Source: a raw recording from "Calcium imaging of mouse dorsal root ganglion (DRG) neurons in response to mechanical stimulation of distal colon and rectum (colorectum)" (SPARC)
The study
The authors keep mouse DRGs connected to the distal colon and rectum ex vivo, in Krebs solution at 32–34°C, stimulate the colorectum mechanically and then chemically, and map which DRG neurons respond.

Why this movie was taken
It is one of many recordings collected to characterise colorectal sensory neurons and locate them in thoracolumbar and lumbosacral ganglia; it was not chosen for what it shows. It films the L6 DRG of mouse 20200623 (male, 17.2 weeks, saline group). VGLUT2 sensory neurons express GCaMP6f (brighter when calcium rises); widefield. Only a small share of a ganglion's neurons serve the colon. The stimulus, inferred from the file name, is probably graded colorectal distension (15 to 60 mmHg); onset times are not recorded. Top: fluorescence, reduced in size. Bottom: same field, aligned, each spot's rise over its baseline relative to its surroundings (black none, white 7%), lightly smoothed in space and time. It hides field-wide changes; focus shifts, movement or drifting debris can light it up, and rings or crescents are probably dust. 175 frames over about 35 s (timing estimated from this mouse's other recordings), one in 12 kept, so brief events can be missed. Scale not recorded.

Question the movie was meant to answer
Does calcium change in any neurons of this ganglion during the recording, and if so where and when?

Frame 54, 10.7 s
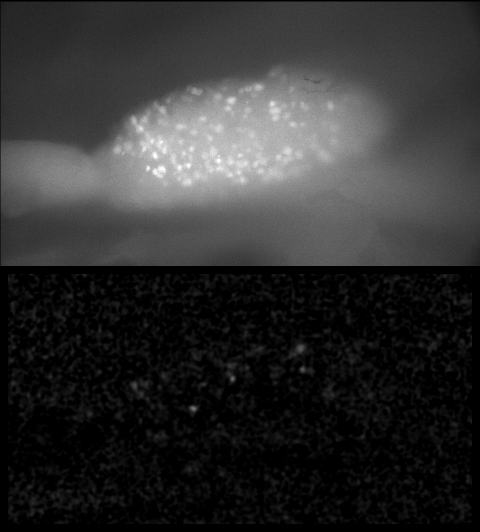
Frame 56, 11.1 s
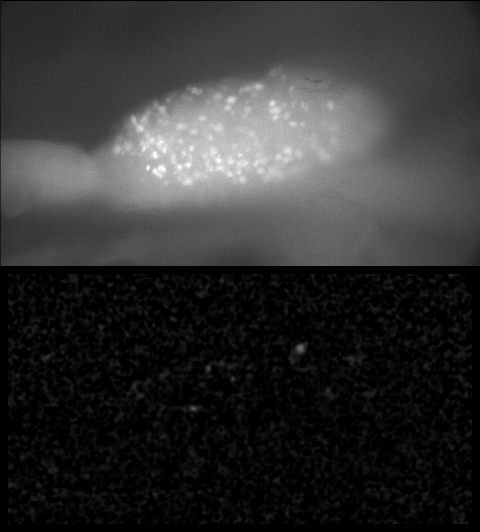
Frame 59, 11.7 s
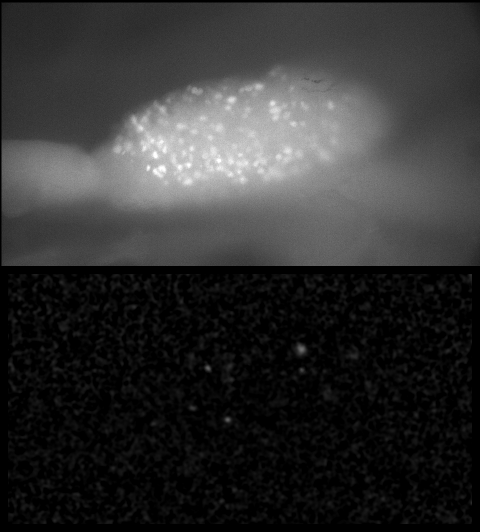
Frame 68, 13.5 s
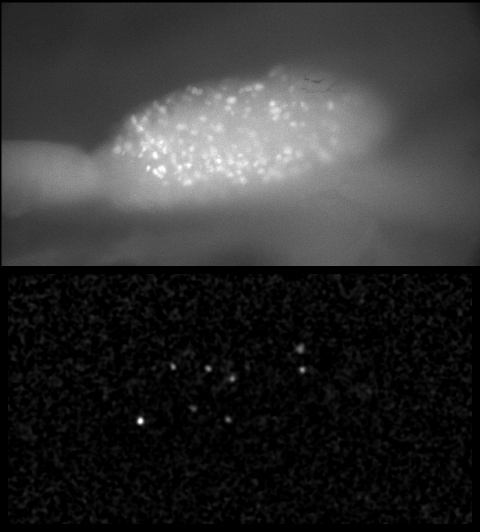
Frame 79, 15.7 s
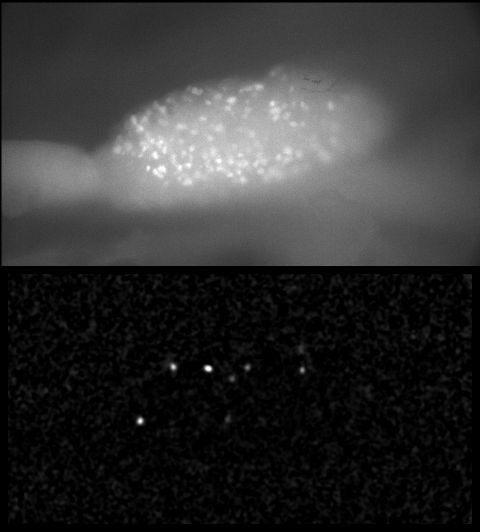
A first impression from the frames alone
One neuron starts firing in the first gap and later stays high for 20 s, through and beyond the steps. Seen: after a brief burst near 8.7 s, this soma begins its main activity near 11 s, just as the synchronised cells are falling. It pauses at 12.9 s, then stays near the display limit from about 15 s to 35 s, across two gaps and about 5 s past the last discharge. Inference: a switch into persistent firing, ongoing spontaneous discharge, a very slowly adapting or sensitised afferent, or calcium held high without spikes. The display limit hides any modulation by the steps, so independence from the stimulus is not proven.

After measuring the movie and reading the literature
One gut-ganglion neuron stays active between gut stretches
In a mouse ganglion that senses the bowel, one of ten active nerve cells lit up during what were probably bowel stretches and stayed bright for about 20 seconds, through two pauses and about 5 seconds past the end; in another recording it was already bright at the start and flickered later, so it probably fires out of step with the stretch, although what started it is unknown.

What was not tested comes first: no spikes, pressure, stimulus times or drug block were recorded, so cause and mechanism remain open.

What is seen is firm. Of ten active cells traced in this L6 ganglion, three fall in every gap between four blocks of activity of about 5 s, the length of the pressure steps in the paper. One, cell A, behaves differently. It is silent for six seconds, rises weakly in the first block, starts its main rise in the first gap at 10.7 s, dips partly at 12.9 s and reaches about 14% by 15.7 s. It ends at 11-12%, about 5 s after the step-locked cells begin their final decay. The remaining six are not clearly locked either, and one of them, E, also keeps a tail, so A is the extreme of a range.

The first reader feared that the display limit hid the steps. In unclipped fluorescence, A drops by 0.7 and 0.2 points in gaps 2 and 3, against more than 6 for cell C. Modulation above about 1.6 would have been detected; smaller modulation, or modulation hidden by a saturated indicator, remains possible. Movement, focus, registration and image processing do not explain it: 113 control somata moved at most 1.3 contrast points against 12.7, and the unregistered trace agrees.

In a second recording at the same focal level (Lyr2_3, shear), A is bright before a shear-responding neighbour starts, falls to its silent level, and later gives at least one large burst with no equal among 416 control sites. Its smaller bursts are weak evidence. Four bursts decay in 0.9-1.7 s, so a 20 s plateau implies continuing calcium entry, most simply steady firing (inference). The group's earlier paper gives a similar return time of 1-2 s and says that signals merge above about 4 Hz.

A trigger by distension is not excluded, since A was silent before step 1 and built up over two steps. Against a special role for distension, a different soma, M, rises and stays bright in Lyr2_3 from its first seconds. The lower panel nearly hides M, so my first screen of other movies with that panel is withdrawn. The rescreen found no such plateau in Lyr1_2 and one transient one in Lyr1_3; the two S1 movies could not be tested.

The text of the source paper does not discuss ongoing activity; its figures were unavailable. Spontaneous activity in DRG somata is already known from calcium imaging, chiefly in inflamed animals (PMC11017743). What is left is one colon-connected example from a saline mouse, useful as a warning that step-based classes can miss or misplace such cells.

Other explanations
1. Distension-triggered, slowly adapting or long after-discharge (including a switch into persistent firing): 23%. For: silence before step 1, small rise in step 1, build-up in step 2, hint of a drop in gap 2. Against: main rise in a gap, dip during step 2, no drop in gap 3, bright before the shear response in Lyr2_3.
2. Response to something the steps set in motion (contraction, retained fluid, residual pressure): 8%. For: late onset. Against: no direct evidence; nothing was recorded that could test it.
3. Calcium held high without spikes, or a failing cell: 7%. For: smooth plateau; a slow rise and hold in M as well. Against: return to silent contrast and bursts decaying in 0.9-1.7 s. Only a channel block would settle it.
4. Indicator saturation: not a cause, but it could hide steps in an already fast firing rate. Clipping of camera and display is ruled out at this cell; indicator saturation is not.
5. Focus, registration, dust or bleaching: <2%. Against: 113 control somata, unregistered traces, spot moves with the tissue between movies.

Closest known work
Nearest: PMC11017743 (opened in parts). Same: DRG somata with ongoing calcium transients; lidocaine on the nerve revealed the true baseline; GCaMP6 said to saturate near 0.5 Hz. Differs: in vivo L4, inflamed limb, GCaMP6s; calls such activity rare in healthy individuals. Left as new: only one colon-connected L6 example from a saline mouse, unproven as spontaneous.
PMC6513768 (Guo 2019, opened in parts). Same: group, mouse line, L6, stimuli; 791 afferents. Differs: no ongoing or post-stimulus firing in the passages read.
PMC3791392 (opened in parts). Same: maintained calcium discharge in mouse rectal afferents, abolished by TTX. Differs: nerve endings, and only while stretch is maintained; none in slack colon.
PMC6288476 (one passage read). Pelvic muscular afferents adapt slowly to maintained distension; differs: says nothing there of firing through pressure-free gaps.
PMC7991386: source paper, opened; see above.

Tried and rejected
Processing as the cause: rejected. The lower panel (aligned, smoothed, local baseline, clipped at 7%) was not used for the claim; the plateau is in the top panel, unregistered and in absolute counts. Shrinking and widefield blur could mix in light from cells above or below, but the change is soma-sized and peaks at one soma. Keeping 1 frame in 12 can miss spikes and short dips, so 'unbroken' means at ~5 frames/s; it cannot create a 20 s rise.
Withdrawn: the lower-panel screen of other movies, and the single 0.8 s tau from one burst, replaced by 0.9-1.7 s from four. Downgraded: the count of nine or ten small bursts.
Lyr1 and Lyr2 as two planes of one run (the rig can do this): unlikely; C misses step 1 in Lyr1_2 and the dimming at 10-11 s is absent there. First registration script failed and was rerun.

